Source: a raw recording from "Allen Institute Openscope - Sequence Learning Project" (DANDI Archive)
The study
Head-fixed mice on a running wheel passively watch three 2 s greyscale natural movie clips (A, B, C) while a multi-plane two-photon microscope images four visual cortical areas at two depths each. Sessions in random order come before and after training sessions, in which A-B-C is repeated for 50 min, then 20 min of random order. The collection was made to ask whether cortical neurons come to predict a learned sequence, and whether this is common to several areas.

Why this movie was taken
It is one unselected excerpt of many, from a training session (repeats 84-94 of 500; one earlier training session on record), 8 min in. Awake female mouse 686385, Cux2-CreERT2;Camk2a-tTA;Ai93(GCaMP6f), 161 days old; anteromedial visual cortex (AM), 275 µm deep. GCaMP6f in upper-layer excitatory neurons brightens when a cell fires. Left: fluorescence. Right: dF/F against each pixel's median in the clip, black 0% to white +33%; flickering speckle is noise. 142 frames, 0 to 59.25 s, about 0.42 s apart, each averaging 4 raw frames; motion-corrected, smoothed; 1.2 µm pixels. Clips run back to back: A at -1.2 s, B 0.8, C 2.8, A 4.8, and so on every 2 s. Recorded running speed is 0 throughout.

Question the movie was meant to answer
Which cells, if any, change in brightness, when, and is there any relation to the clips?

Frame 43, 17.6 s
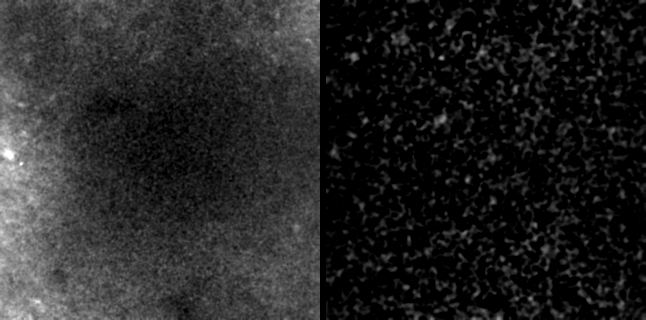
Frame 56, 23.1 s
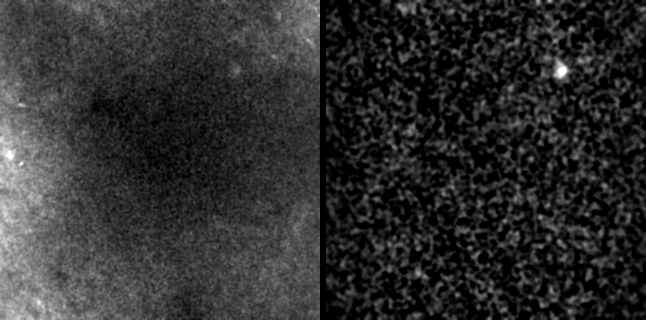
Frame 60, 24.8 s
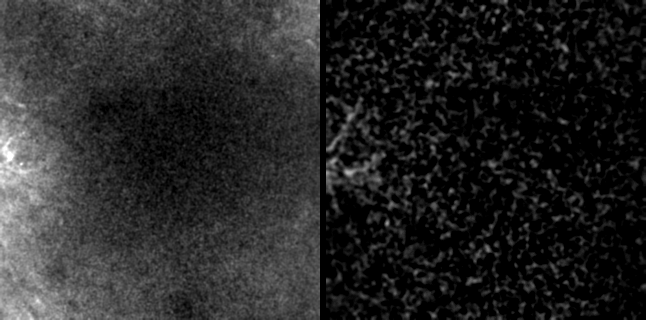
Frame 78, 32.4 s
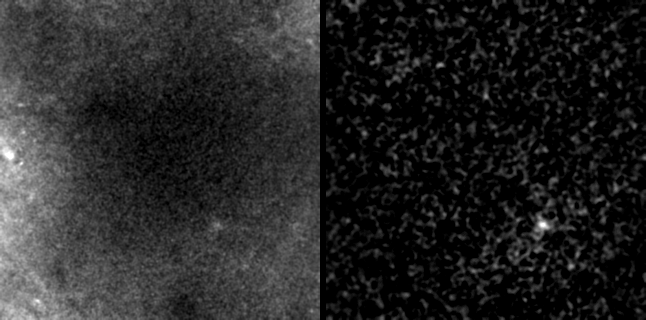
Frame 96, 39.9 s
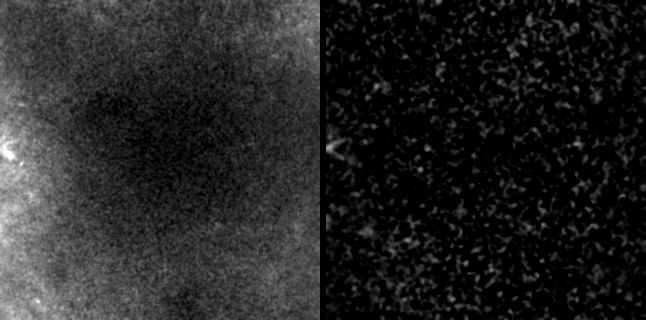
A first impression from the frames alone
Weak late-B activity in five consecutive cycles in a cell whose only strong burst came at A onset. Seen: weak brightening at 14.3, 19.8-20.2, 26.1, 31.9 and 38.2 s, about 1.0-1.5 s into B in five B clips in a row. It is absent in the next two B clips and returns later in B at 56.7 s (1.9 s in). Its strongest burst, at 5.0 s, begins 0.2 s into A. Inference: this is the most regular single-cell recurrence in the clip, more consecutive than the corner cell or the cell below the puncta. A small response to late-B content, or activity building before C, would both look like this. The run of cycles followed by dropout could also reflect drifting excitability.

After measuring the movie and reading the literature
One cell repeatedly lights up during clip B
A single nerve cell at the edge of the view brightened weakly in the second half of film clip B in six of ten showings, five of them in a row, but what is very probably the same cell did so in only one of twenty showings on two other days, so a lasting link to that clip is not established.

The observation holds, the link to the clip is only partly supported, and it did not repeat. A neuron cut by the upper border brightens weakly late in clip B in 6 of 10 showings: five in a row, then two without, then once more. Its one strong burst starts at A onset. The two B clips before the run were silent too, and there was low activity in C and A at 15.5-17.2 s; the reader mentions neither.

What speaks against locking comes first. If the burst cycle is kept, family-wise p over 25 ROIs is 0.09-0.13. Two other movies show the same field, and what is very probably the same cell, judged by position alone, was active late in B in 1 of 10 showings three days earlier in random order, and in 0 of 10 six days later in A-B-C order. What speaks for it: after the burst no shift of 3000 does as well as the data, family-wise, though leaving the burst out is a choice made after seeing it; five of six peaks lie within 0.35 s; and the statistic is highest at the true 6 s period.

The raw excerpt could mislead in three ways. Ten of 500 repeats can catch a lucky run. Averaging four frames rounds peak times to 0.42 s and makes a false trend of earlier peaks. The dF/F panel rests on the clip's own median, so I used the left panel; motion, border strips and neuropil do not produce the events.

Build-up before C is unlikely: in all five consecutive cycles the signal peaks 0.5-0.9 s before C and is falling by C. An unreliable response to the second half of B fits this clip best, at about 60%; chance or state is about 28%. Visual drive itself is untested.

Six days later the cell was active around A onset in 5 of 9 cycles. I first took this as a change of preferred moment. Four of the five fall in the half of the clip with running; in the still half it is 1 of 4, with no locking (p=0.61), and there is activity in C as well. Running could account for it.

Cells with several sparse movie episodes whose gains vary, and whose peaks come and go between sessions, are known in V1 (nearest PMC8397766), and AM-PM cells are mostly movie tuned. One possible AM example is all that is left. No source paper was found. The test still needed is all 500 repeats on each day, with running and pupil taken into account.

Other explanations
1. Spontaneous or state-driven transients that line up by chance, or a roughly 6 s internal rhythm: about 28%. For: family-wise p=0.09-0.13 with the burst cycle, no repeat on other days (1/20), off-phase events, long silent runs; running may affect this cell on day 167 (mean 4% moving, 1% still; correlation 0.19). Against: phase regained after a 17 s gap (56.7 s), period tuning, the post-burst test.
2. Activity building up before C (anticipation): about 6%. Against: in 5 of the 5 consecutive cycles the trace peaks 0.5-0.9 s before C and is falling by C; 1 of 6 events (56.7 s) peaks at the B-C boundary. It is 0 of 10 on day 167, after three earlier training sessions.
3. Two overlapping cells, one giving the burst and one the late-B events: about 5%. A neighbour lies about 9 px away, but the burst centroid is x 24.5 against 22-24.7 for weak events, and the neighbour position has no late-B events above threshold.
4. Border, motion, neuropil or bleaching artefact: about 1%.

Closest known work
Nearest: PMC8397766 (passages read), Marks and Goard: V1 cells have about 2.4 response events per 30 s movie, and individual peaks are gained and lost across sessions. Same: natural movie, two-photon, change between days in which peak is present. Differs: V1, many trials and cells. What is left as new: only one AM example in a looped three-clip sequence.
PMC8397750 (passages read), Xia et al.: sparse movie-locked episodes, timing stable, gain varying per episode across weeks, high trial variability. Differs: V1.
PMC10619982 (passages read): 97% of LGN, V1 and AM-PM cells have movie-fields, in immobile mice too. Same: AM, passive movie. Differs: Neuropixels, one 30 s movie.
PMC10849505 (passages read): sequence training in V1; drift within a 30 min session; ramping before sequence onset present without training. Differs: 250 ms static elements, grey gap.

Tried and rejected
- Motion or border shifts: at most 0.2 px, no strip-wide change.
- Neuropil: ring at most 2% in the active B clips, raw trace unchanged in pattern.
- Saturation: 6 saturated pixels, in burst frame 14 only.
- Earlier and earlier peaks in the first four events: rejected, frames 35, 49, 63 and 77 are exactly 14 frames (5.88 s) apart, so the 0.12 s step is sampling.
- A training-related shift to A onset: not supported once running is separated.
- A second phase-locked patch at (239, 21): no peak above 2.8 MAD.
- Corner cell (15, 277): early-B events at 13.4, 19.8 and 31.5 s plus others. Cell (209, 22): scattered, mostly in A.
- Shared mean cycle on the two training days: correlation -0.17.
- Late B, day 161 v random order on day 158: 6/10 v 1/10, p=0.057.

